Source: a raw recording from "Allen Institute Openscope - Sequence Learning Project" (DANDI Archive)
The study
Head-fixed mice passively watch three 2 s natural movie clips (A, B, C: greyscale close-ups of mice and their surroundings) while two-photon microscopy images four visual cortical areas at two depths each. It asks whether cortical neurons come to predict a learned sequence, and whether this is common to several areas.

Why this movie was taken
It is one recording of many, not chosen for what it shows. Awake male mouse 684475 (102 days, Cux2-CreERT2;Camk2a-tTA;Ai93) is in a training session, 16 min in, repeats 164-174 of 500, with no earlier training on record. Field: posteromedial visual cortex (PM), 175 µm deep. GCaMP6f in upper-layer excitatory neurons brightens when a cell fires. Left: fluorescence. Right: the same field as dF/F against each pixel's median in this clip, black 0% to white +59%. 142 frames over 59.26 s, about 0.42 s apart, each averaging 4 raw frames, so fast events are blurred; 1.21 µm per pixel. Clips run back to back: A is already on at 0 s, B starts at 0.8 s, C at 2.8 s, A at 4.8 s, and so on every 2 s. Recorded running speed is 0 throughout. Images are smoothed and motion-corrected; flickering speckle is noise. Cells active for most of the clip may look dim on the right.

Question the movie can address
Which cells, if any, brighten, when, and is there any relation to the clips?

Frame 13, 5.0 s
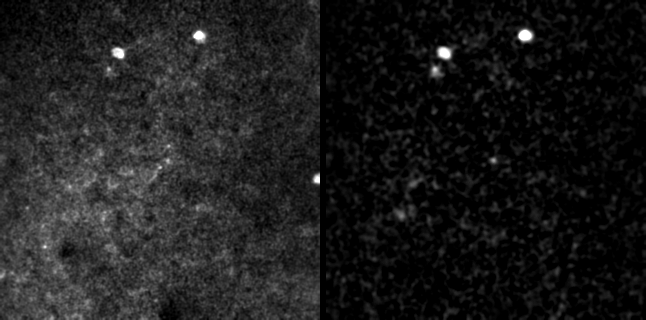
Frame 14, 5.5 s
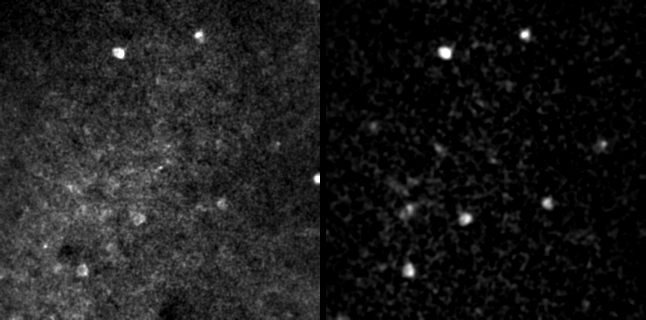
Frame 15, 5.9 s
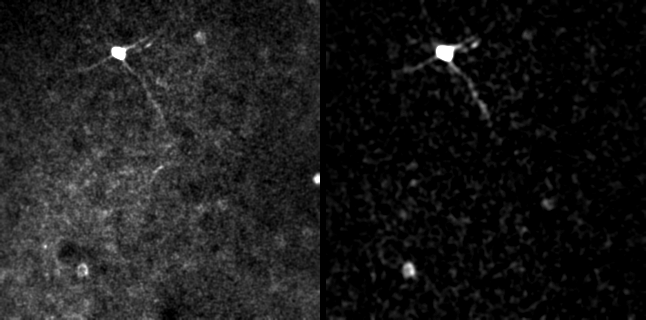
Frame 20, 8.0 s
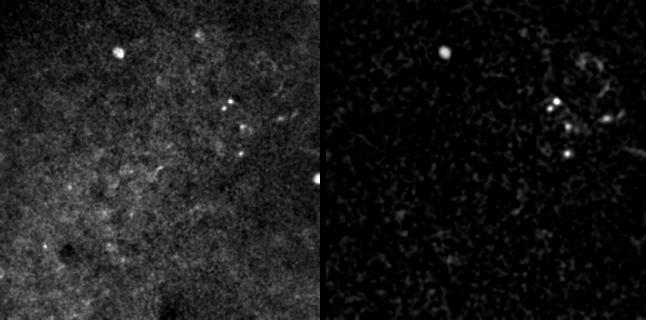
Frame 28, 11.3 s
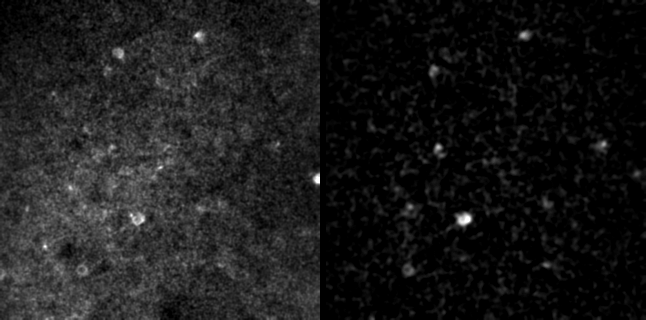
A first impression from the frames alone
Two cells of the boundary relay fail in the same cycles, unlike the other cells. By the notes, the small soma lit at A onset in eight of ten cycles (5.0, 10.9, 17.2, 23.1, 29.0, 35.3, 47.1, 53.0 s). The C-to-A neuron fired strongly before or at those same eight boundaries. Both failed at 40.8 s. At the last boundary the C-to-A neuron was weak for one frame (58.8 s) and the small soma was not lit by 59.3 s. The summary stresses that cells fail in different cycles, but this pair appears matched trial by trial. If real, late-C firing and the early-A response share an input or a local gate, or the first helps drive the second. The small soma stays near A onset while the C-to-A neuron begins anywhere from about 0.4 to 1.2 s earlier, so simple monosynaptic relay is unlikely and a shared excitability is more plausible. There are only two shared failures, and the last A is cut short, so this could be chance.

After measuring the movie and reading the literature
Two cells' shared failures did not recur
Two neurons in a mouse visual area were silent or weak on the same two of ten repeats of a movie sequence, but when the same cells were found again five days later the match did not recur, so chance is the simplest explanation, although weak shared excitability remains untested.

First, what could not be tested: the claim needs trial-by-trial correlation over all 500 repeats with pupil and eye position. Here there are ten cycles per clip and no eye data. The one replication available came out against it.

In posteromedial visual cortex, one neuron brightens late in clip C and a smaller cell just after A begins. The small cell responded in 8 of 10 cycles and was dark at 40.8 and 58.8 s. The late-C cell failed at 40.8 s and was weak (28%), not silent, at 58.8 s, where the excerpt ends at +0.46 s. So the match is one clean shared failure plus one partial. Motion, focus and brightness do not explain it; four-frame averaging could hide single spikes.

Is it special to this pair? Evidence is mixed. Its correlation (0.41, p=0.24) ranks 15th of 28 pairs, and 6 of 8 measured cells were low at 40.8 s. Yet with failure defined as below 40% of maximum, only this pair matches exactly, and shuffling produces any exact match in just 2.85% of cases. At 22.8 s the other six cells were low while both of these fired. With cuts of 10 to 20% the match is no longer exact.

The same two cells are found in two later movies. In training session 3, the late-C cell was silent at 20.8 s while the small cell fired 31%. Pooling both training clips gives 17 cycles with both, 1 with neither and 1 of each alone (p=0.195); pooled rank correlation is +0.30 (p=0.10). A weak positive correlation therefore remains possible.

In random order, clip A after grey drove the small cell in 2 of 2 cases without the late-C cell. The late-C cell fired in 10 of 10 fully seen C clips, and in the 7 not followed by A the small cell stayed dark. That argues against one cell driving or gating the other. It does not test shared excitability; the three C-to-A transitions there even rank alike (1 in 6 by chance). Firing-cycle amplitudes show no correlation, but the late-C cell is saturated at its peaks, so this is weak evidence.

Seen: two clip-locked, unreliable cells, with a match that did not recur in the one testable movie. Inferred: coincidence (about 65%), or partly shared gain (about 27%). Cause is untested, and the claim covers only these two cells in one mouse. Unreliable, well-timed movie responses (PMC8397750) and shared gain (PMC4534383) are both known. No source paper was found, and the record reports no such pair. Nothing new is established.

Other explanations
1. Gain, arousal or eye position shared by part of the population, about 27%. For: 6 of 8 cells low at 40.8 s; pooled rho +0.30. Against: n82 (57%) and n221b (42%) responded at 40.8 s; at 22.8 s six cells were low but the pair fired; not significant. Untested: pupil and eye position.
2. Pair-specific shared input or excitability in session 1, about 6%. For: exact match at the 40% cut. Against: one clean dissociation in session 3; 28% response at 58.8 s.
3. The C-to-A neuron drives or is needed by the small soma, about 1%. Against: 2 of 2 A-after-grey responses without it; 7 of 7 late-C responses not followed by A without small-soma firing; variable lag.
4. Artefact, about 1%. Focus and motion excluded as far as measured. Averaging four raw frames and smoothing could hide a single-spike response, so "failure" means no visible transient. Excerpting truncates the last cycle and, with only ten cycles, invites coincidence. Neither makes the 40.8 s failure.

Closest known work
Nearest: PMC8397750 (Xia 2021; opened, passages). Same: mouse visual cortex cells answer repeated natural movies in sparse, well-timed but stochastic episodes. Differs: V1, GCaMP6s, across weeks, and no matched pair in the passages read.
PMC4534383 (The Nature of Shared Cortical Variability, 2015; opened, passages). Same: shared multiplicative and additive fluctuations across a population, also in awake mouse V1. Differs: gratings and electrodes, V1.
PMC4725109 (Schulz 2015; opened, passages): noise correlations of 22,705 cat V1 pairs depend on distance, tuning, firing rate, spike width and isolation. Differs: anaesthetised cat.
PMC10849505 (abstract only): sequence learning and omitted stimuli in mouse V1.
Left as new: nothing established; only an unreplicated match in PM.

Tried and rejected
Focus, motion and brightness: rejected. Global silence at 40.8 s: rejected, two cells respond. My earlier statements that a match among 28 pairs is expected, that both later movies show a double dissociation, and that firing-cycle amplitudes are unrelated were too strong and are withdrawn or narrowed after a check. The 26.8 s cycle of session 3 (small soma 9%, about 3 noise SD) is a weak response, not a dissociation. Stray events against strict tuning: C-to-A neuron 59% at 40.3 to 40.8 s in grey before C; small soma 14% at 37.4 s in clip B (main) and 10% at 6.3 s in grey. Checks hit script errors; missing parts were rerun.

